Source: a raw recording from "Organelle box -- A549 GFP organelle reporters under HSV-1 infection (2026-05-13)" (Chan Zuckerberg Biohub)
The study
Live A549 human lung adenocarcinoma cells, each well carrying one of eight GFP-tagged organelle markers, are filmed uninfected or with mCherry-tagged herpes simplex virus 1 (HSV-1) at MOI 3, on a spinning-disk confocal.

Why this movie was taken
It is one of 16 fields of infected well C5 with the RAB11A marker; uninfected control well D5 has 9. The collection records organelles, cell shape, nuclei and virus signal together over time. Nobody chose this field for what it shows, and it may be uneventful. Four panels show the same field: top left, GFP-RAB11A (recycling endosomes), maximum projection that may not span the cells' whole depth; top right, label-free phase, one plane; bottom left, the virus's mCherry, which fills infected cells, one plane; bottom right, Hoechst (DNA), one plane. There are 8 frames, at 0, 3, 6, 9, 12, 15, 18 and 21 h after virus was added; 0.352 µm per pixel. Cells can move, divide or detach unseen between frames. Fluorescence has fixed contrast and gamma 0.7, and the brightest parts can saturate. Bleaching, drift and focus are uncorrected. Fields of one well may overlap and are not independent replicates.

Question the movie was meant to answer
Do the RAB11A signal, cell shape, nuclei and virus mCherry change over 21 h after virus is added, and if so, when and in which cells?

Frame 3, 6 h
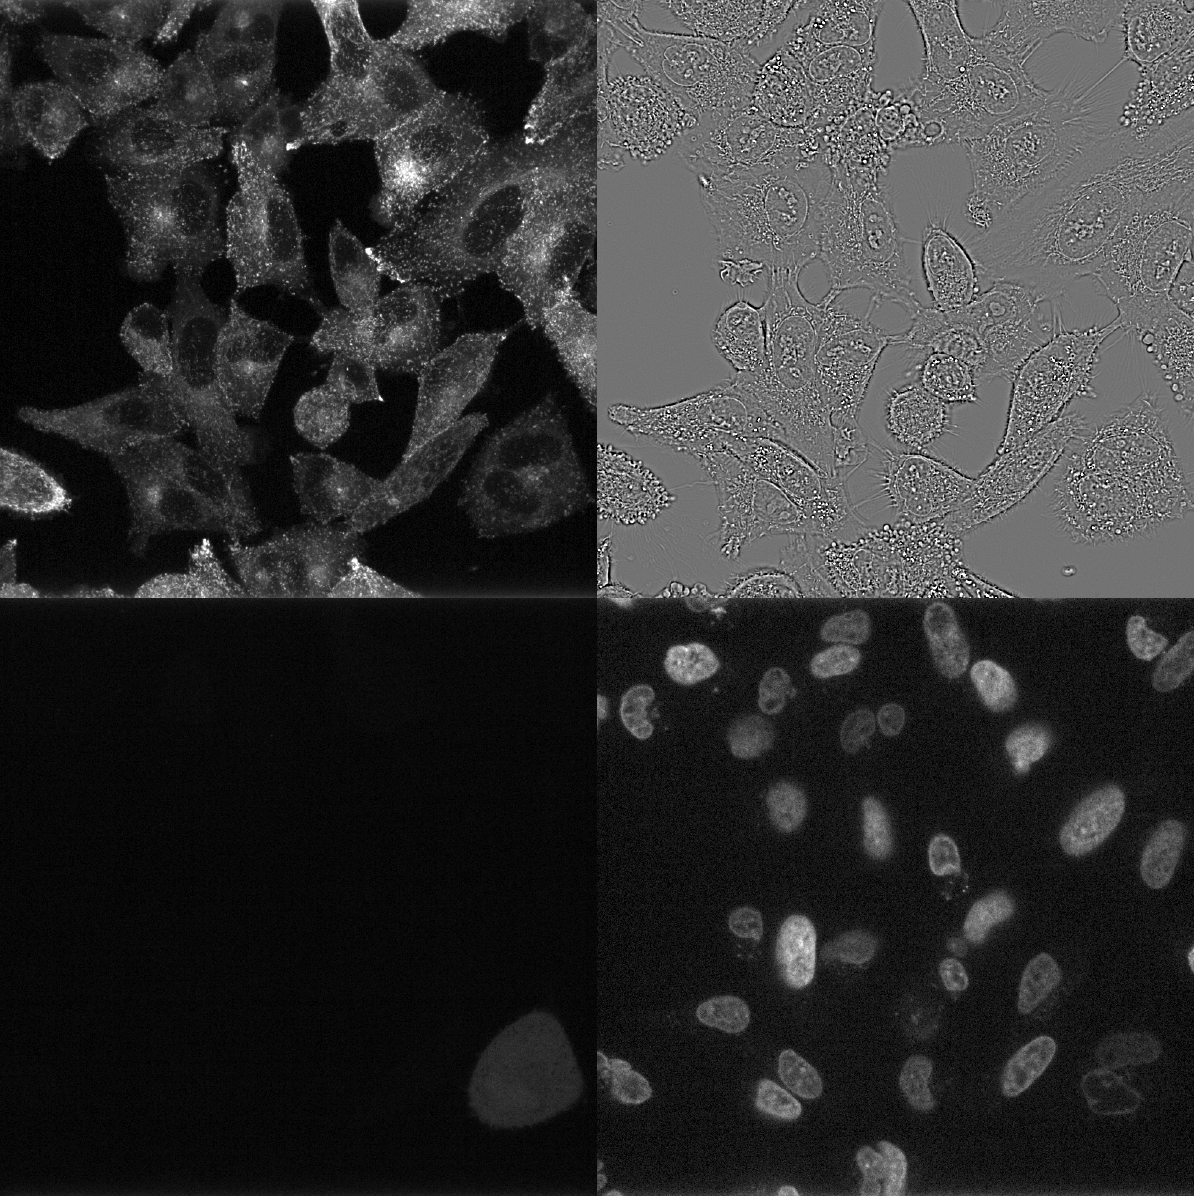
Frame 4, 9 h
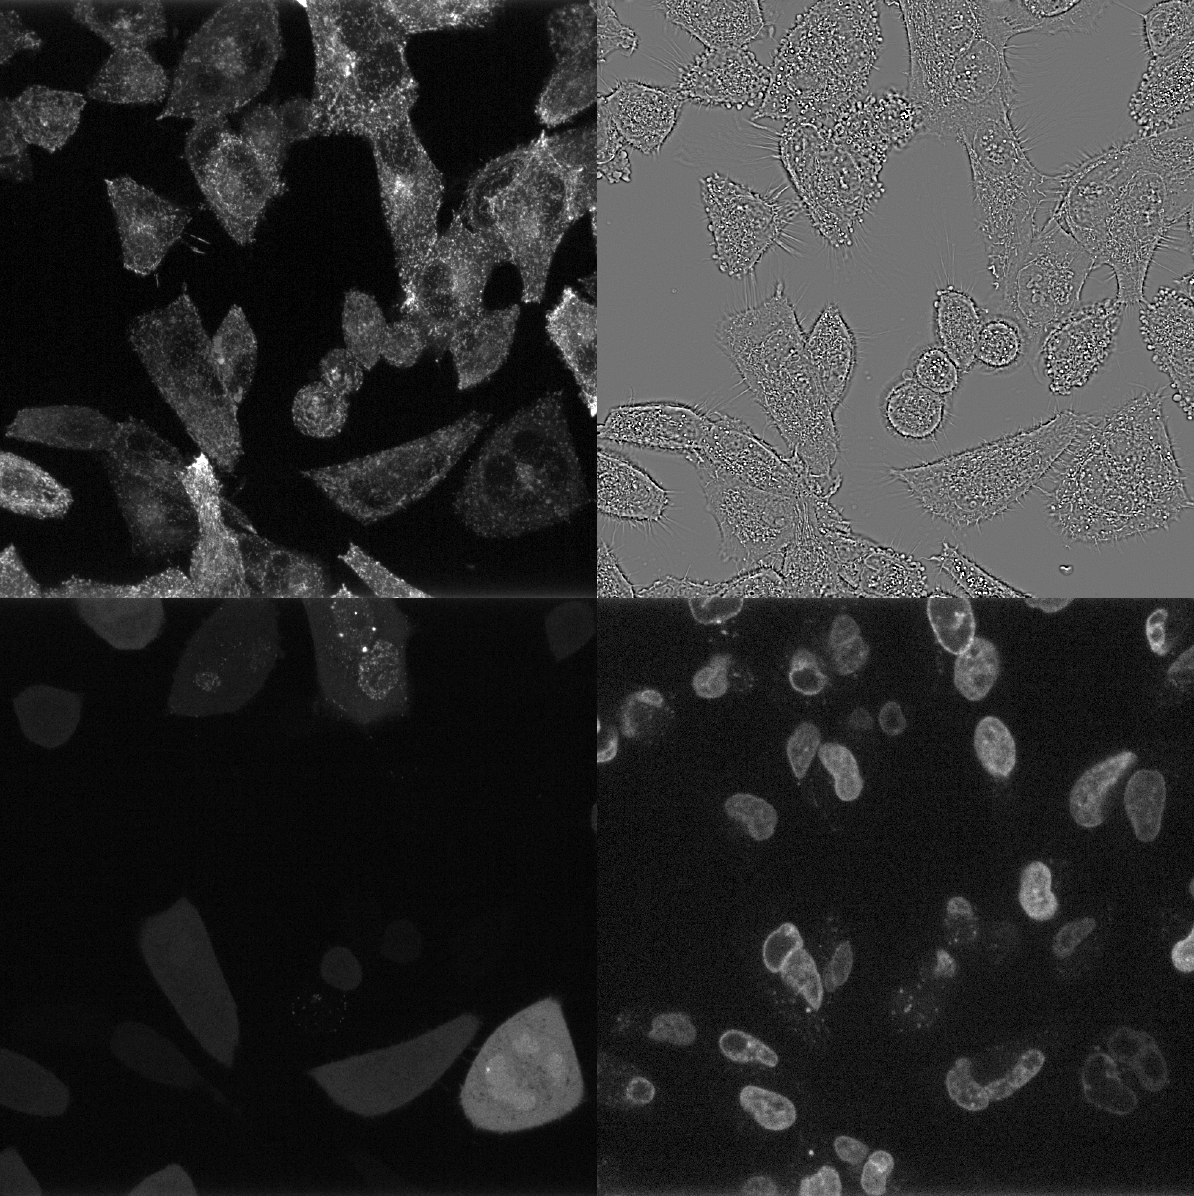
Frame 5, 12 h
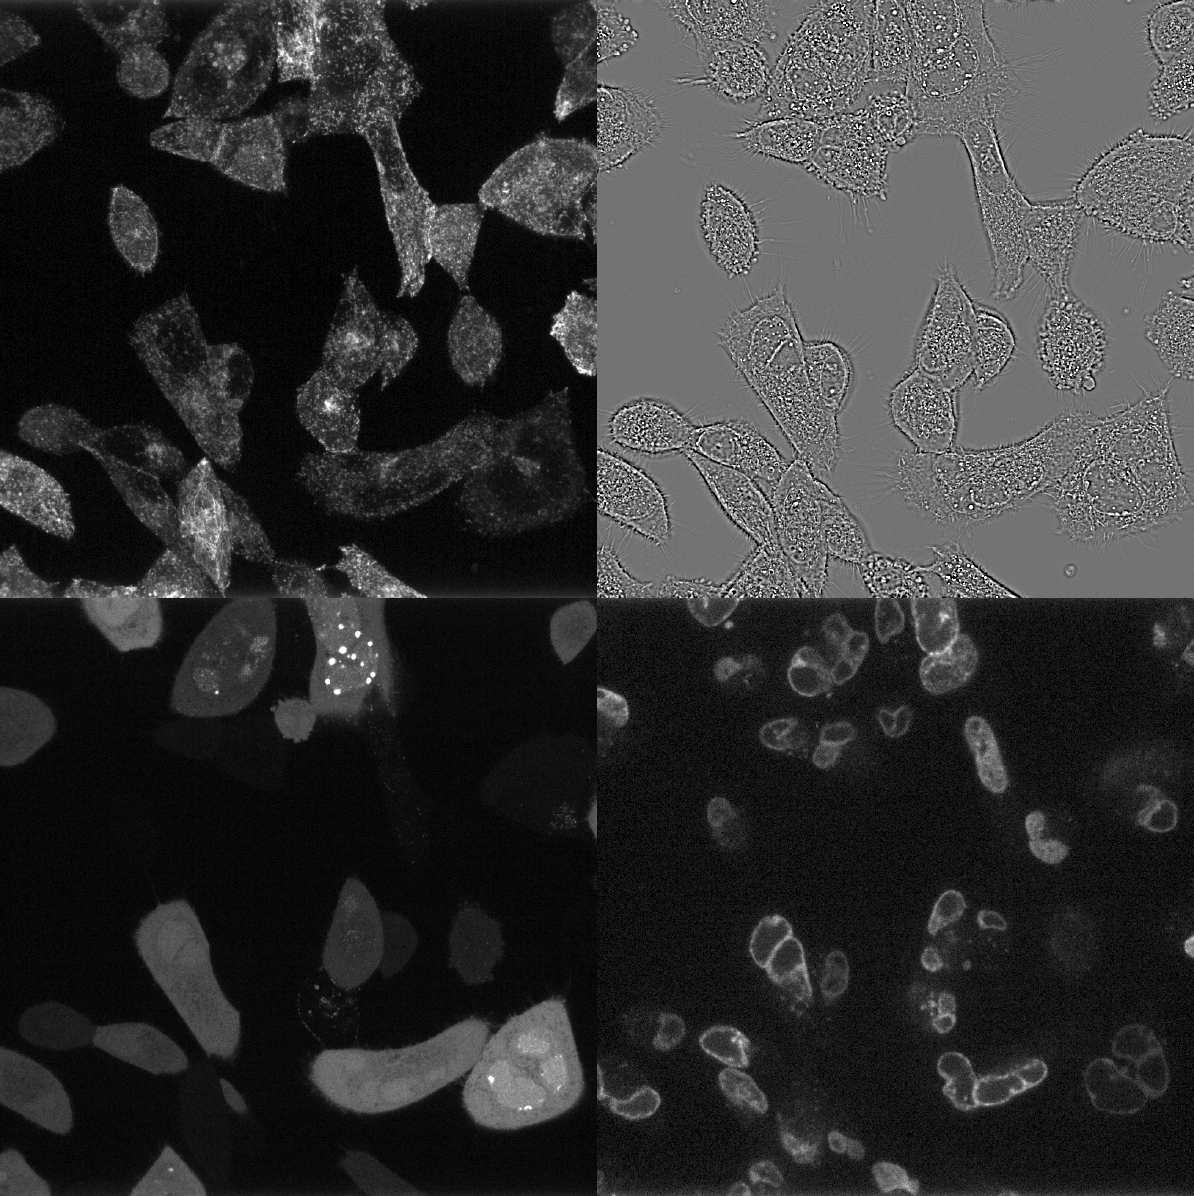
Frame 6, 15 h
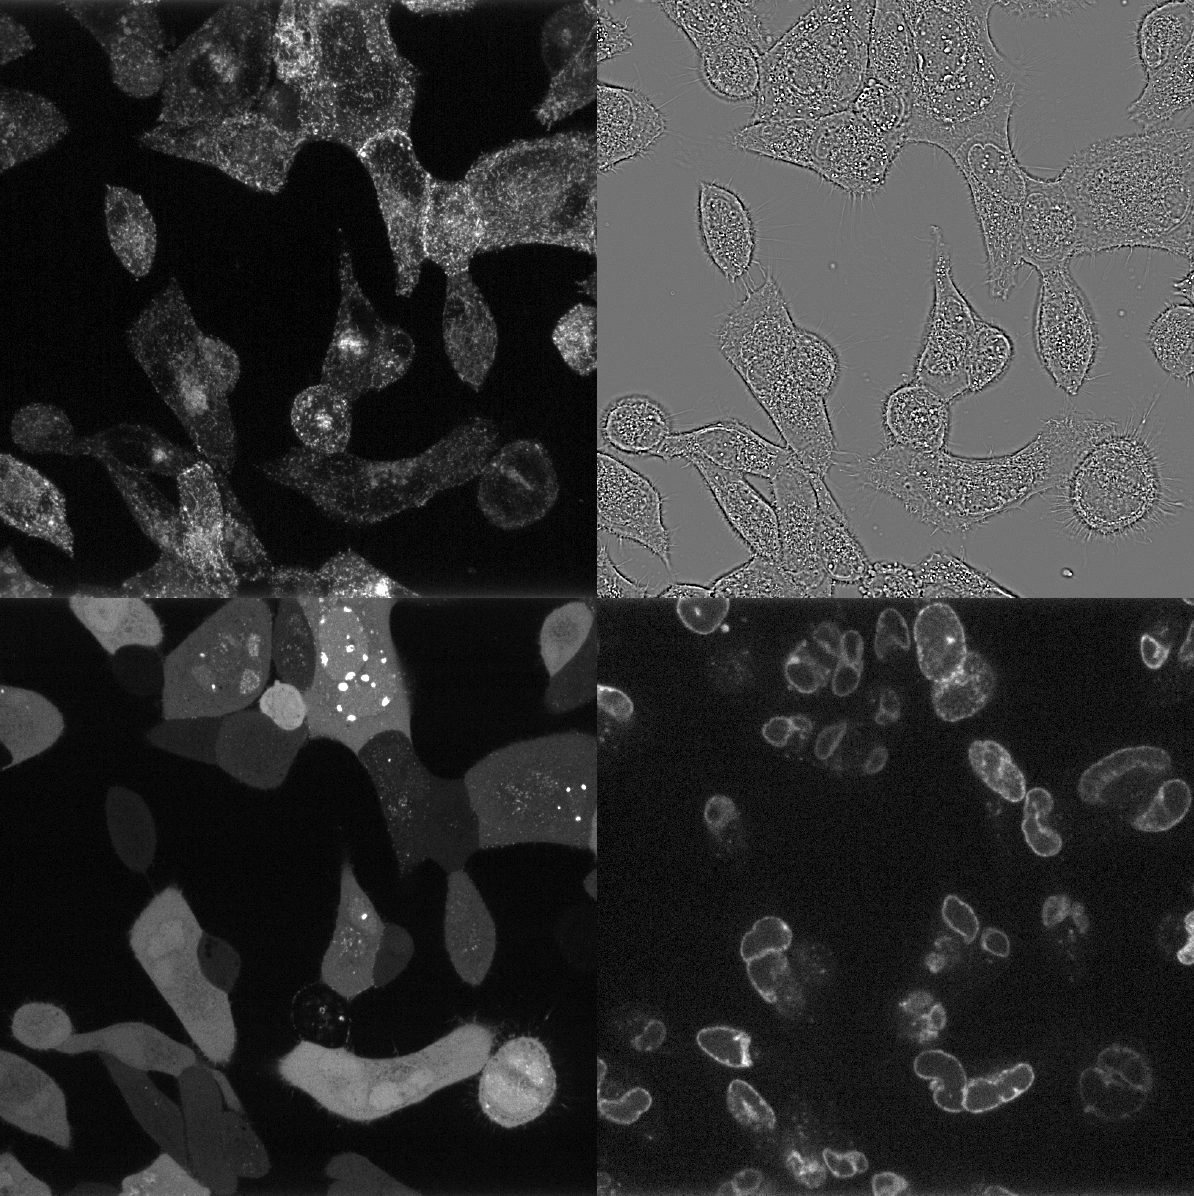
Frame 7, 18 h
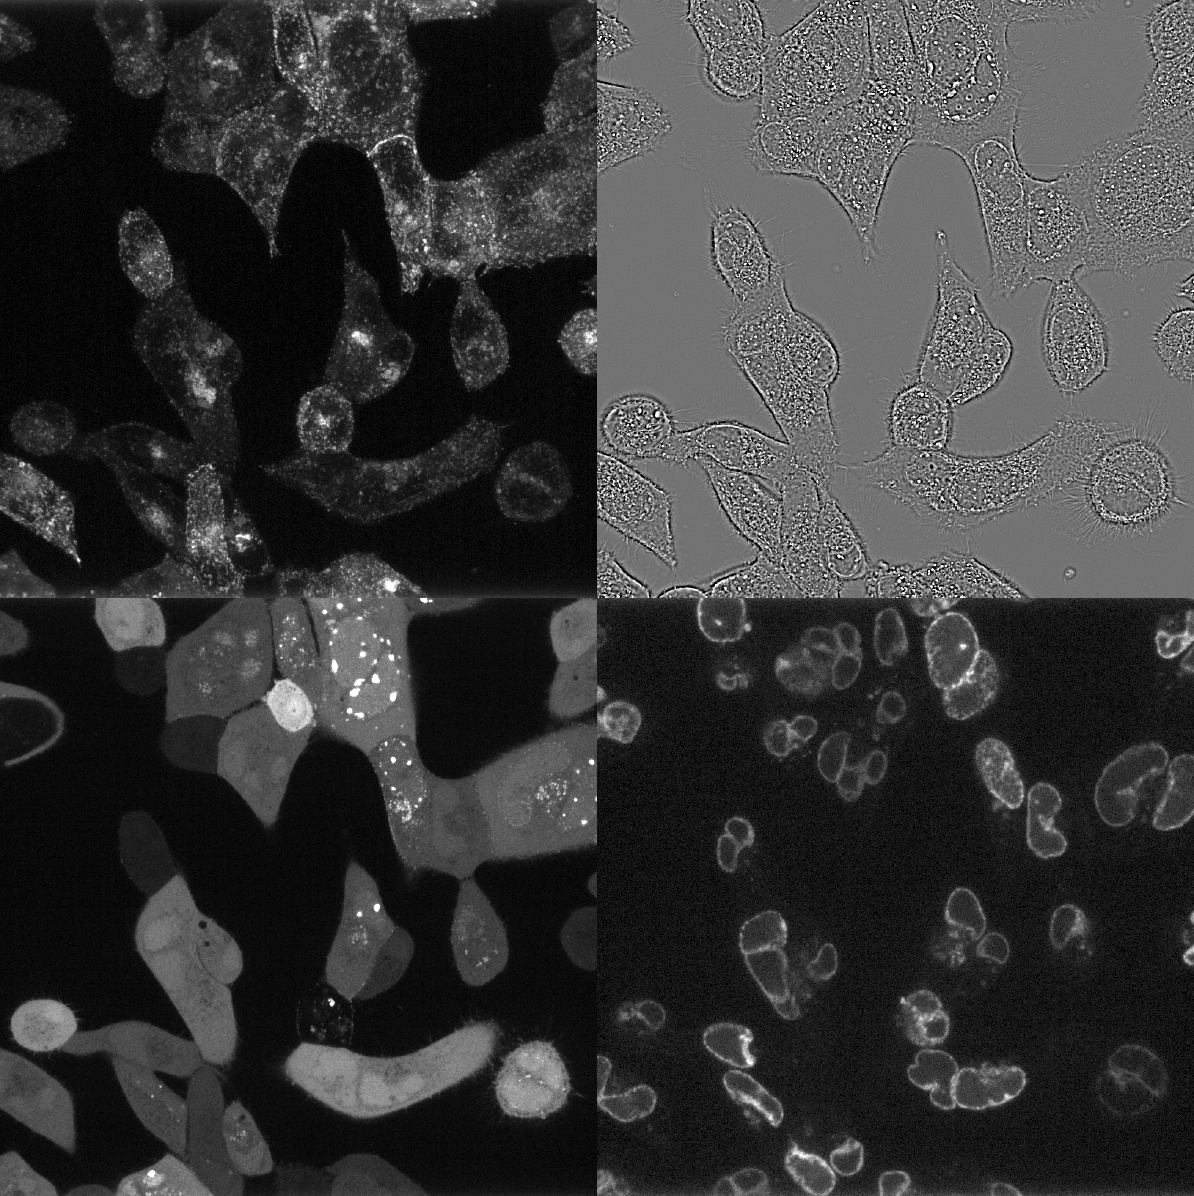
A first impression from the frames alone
Cells contract before their own reporter is detectable, then some respread while expressing it. Seen: at 6 h gaps open and many cells round or narrow while only one is clearly mCherry-positive. From 12 h some of these cells flatten and rejoin neighbours as their mCherry rises. Earlier notes record that uninfected fields keep closing gaps. Inference: adhesion or actin is disturbed early, possibly at entry, by immediate-early products or by signals from neighbours, and the disturbance is partly reversible. Rounding in HSV-1 infection is usually treated as a late, one-way effect. A handling effect specific to this well remains possible.

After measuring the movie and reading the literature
Infected cell sheet shrinks before virus reporter appears
In 4 of 4 filmed fields of one herpes-infected well, and in neither of 2 uninfected fields, the cell sheet pulled apart about two to three hours before the virus's red signal became measurable in half of the cell area; why is untested, and later re-spreading is small and uncertain.

What cannot be tested comes first: there is no mock inoculum, inactivated virus or immediate-early marker, and frames are 3 h apart. The timing below is seen; its cause is not.

A nearly closed sheet of A549 cells pulls apart between 3 and 9 h after HSV-1 is added. In the main field covered area falls from 85% to 57%, and to 51% at 12 h, while nucleus counts stay at 30-37. A mask from the phase panel agrees here and in the two other infected fields where it was run, though less strongly in C5_0. At 6 h 6-13% of cell area carries measurable mCherry; about half does at 9 h. Contraction leads by about 2-3 h in 4 of 4 infected fields, whichever cut-offs are used, and 0 of 2 control fields contract. All four fields come from one well. The lag is an upper estimate of any delay in expression, because mCherry is one plane, gamma-compressed and thresholded; the maximum projection of GFP does not explain the contraction itself.

The order is not universal. Two of four cells followed from 6 to 9 h with almost no mCherry shrink, one does not, and one outline is unreliable; the earliest red cell stays broad until at least 9 h and is round by 15 h.

Respreading is weak. Coverage regains 0-5% by GFP, about 8% by phase in the main field. Of three small bodies followed, one stays larger and two largely fall back. The most striking 'respread' cell lies where two cells lay, has two nuclei and roughly their summed area, which suggests merging; overlap, or a fast rise of mCherry as in a lone neighbour, is not excluded. The right-hand cells rejoin by contact and keep red borders at 15 h.

The best reading, about 60%, is that the cells are already infected and the reporter is late or faint. Reporter-negative nuclei are rim-bright in 32% of 41 at 9 h and 40% of 10 at 12 h, against 10-11% in controls; at 6 h the figures are only 13% and 7%, so the start of contraction is not covered. An effect of inoculum or handling (about 20%) remains open.

There is no source paper. The nearest opened paper, PMC7948757, sees rounding begin as gC-mCherry appears, with ICP0 already visible. PMC10317221 links rounding to late protein synthesis, which argues against an entry cause. What is left as new is the sheet-wide timing against this reporter in A549, a modest extension of known cytopathic effect. Practically, an mCherry-negative cell in these fields at 6-12 h should not be assumed uninfected.

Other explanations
1) Well-wide effect of inoculum, stock, medium or handling, not needing viral genes: about 20%. The test (mock inoculum) cannot be run. For: one infected well; fields contract nearly together; 6 h nuclear sign barely raised. Against: coverage is almost unchanged at 3 h (within about 3% in all four fields and cut-offs), then falls without recovering, and fields turn mCherry-positive.
2) Entry or tegument signalling, or signals from infected neighbours: about 13%. For: C5_0 contracts though 6-18% of area (cut-off dependent) is negative at 21 h; one dark round cell reaches only 17. Against: the reporter-dark examples inspected (one cell, one group) have rim-bright nuclei later.
3) Measurement artefact as the whole effect: about 3%. Maximum projection could alter GFP coverage, but the one-plane phase mask agrees (3 of 3) and cells visibly round. The LAG is less safe: one-plane mCherry, 8-bit gamma display and a cut-off miss faint or thin cells, and 6-pixel erosion under-weights small cells, so it is an upper estimate of delay in expression.
4) A distinct reversible contraction programme: about 4%. Rebound 0-5% by GFP (8% by phase in main); one of three small bodies stays larger.
Merging itself: for, two nuclei, summed area, uniform mCherry in the triangle (78, from 28 and 1), and the left pair (223 vs 39 at 15 h) matching at about 210 at 18 h. Against: RL rises 1 to 32 in the same 3 h with no merger, a shared outline can hide overlap, and the Lobe keeps a border with the triangle at 18 h (73 vs 160).

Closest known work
Nearest: PMC7948757 (opened, passages): live HSV-1 eYFP-ICP0/gC-mCherry in HFF. Same: rounding timed against a reporter. Differs: rounding starts at stage 3, when gC-mCherry appears and ICP0 is already visible. New here: only that, in A549 fields of one well, shrinkage leads a reporter of unknown kinetics by 2-3 h; if this reporter is late-acting, the two agree closely.
PMC6249643 (opened, passages): live HeLa; HSV-1-GFP MOI 10, CPE from 8-10 h; vaccinia shows repeated shrinkage and recovery. Recovery after shrinkage is thus a known kind for a poxvirus.
PMC5671993 (opened, passages): mCherry onset under CMV promoter in Vero, MOI 5, mostly 100-300 min, spread over 3 h; no shape measure. Onset is later here.
PMC10317221 (opened, passages): HSV-1 CPE is rounding and loss of contacts, absent with late translational shutoff; this favours late proteins, against an immediate-early or entry cause.
PMC10374626 (opened, passages): p-ERK raised in uninfected neighbours; no contraction in passages read.
PMC13431605 (abstract only): US3 and F-actin. PMC10385634 (abstract only): ICP4 and Rap1b.

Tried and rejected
Cut-off dependence: lag holds at 1.8-2.8 h in 4 of 4 fields. GFP-only artefact: phase mask agrees in 3 of 3. Cell loss: nucleus counts roughly flat in infected fields. Nuclear rim as evidence of infection at 6 h: inconclusive (13% vs 7%). Failed outlines not used: Early 12 h; Banana 12 h; Spin at several times; LeftTall/LeftLobe separately from 18 h; Tri/Lobe 21 h. Not done: per-cell area at 0-3 h, phase mask on C5_3, four remaining controls. Folder other10 was on disk but not opened by me and not used.

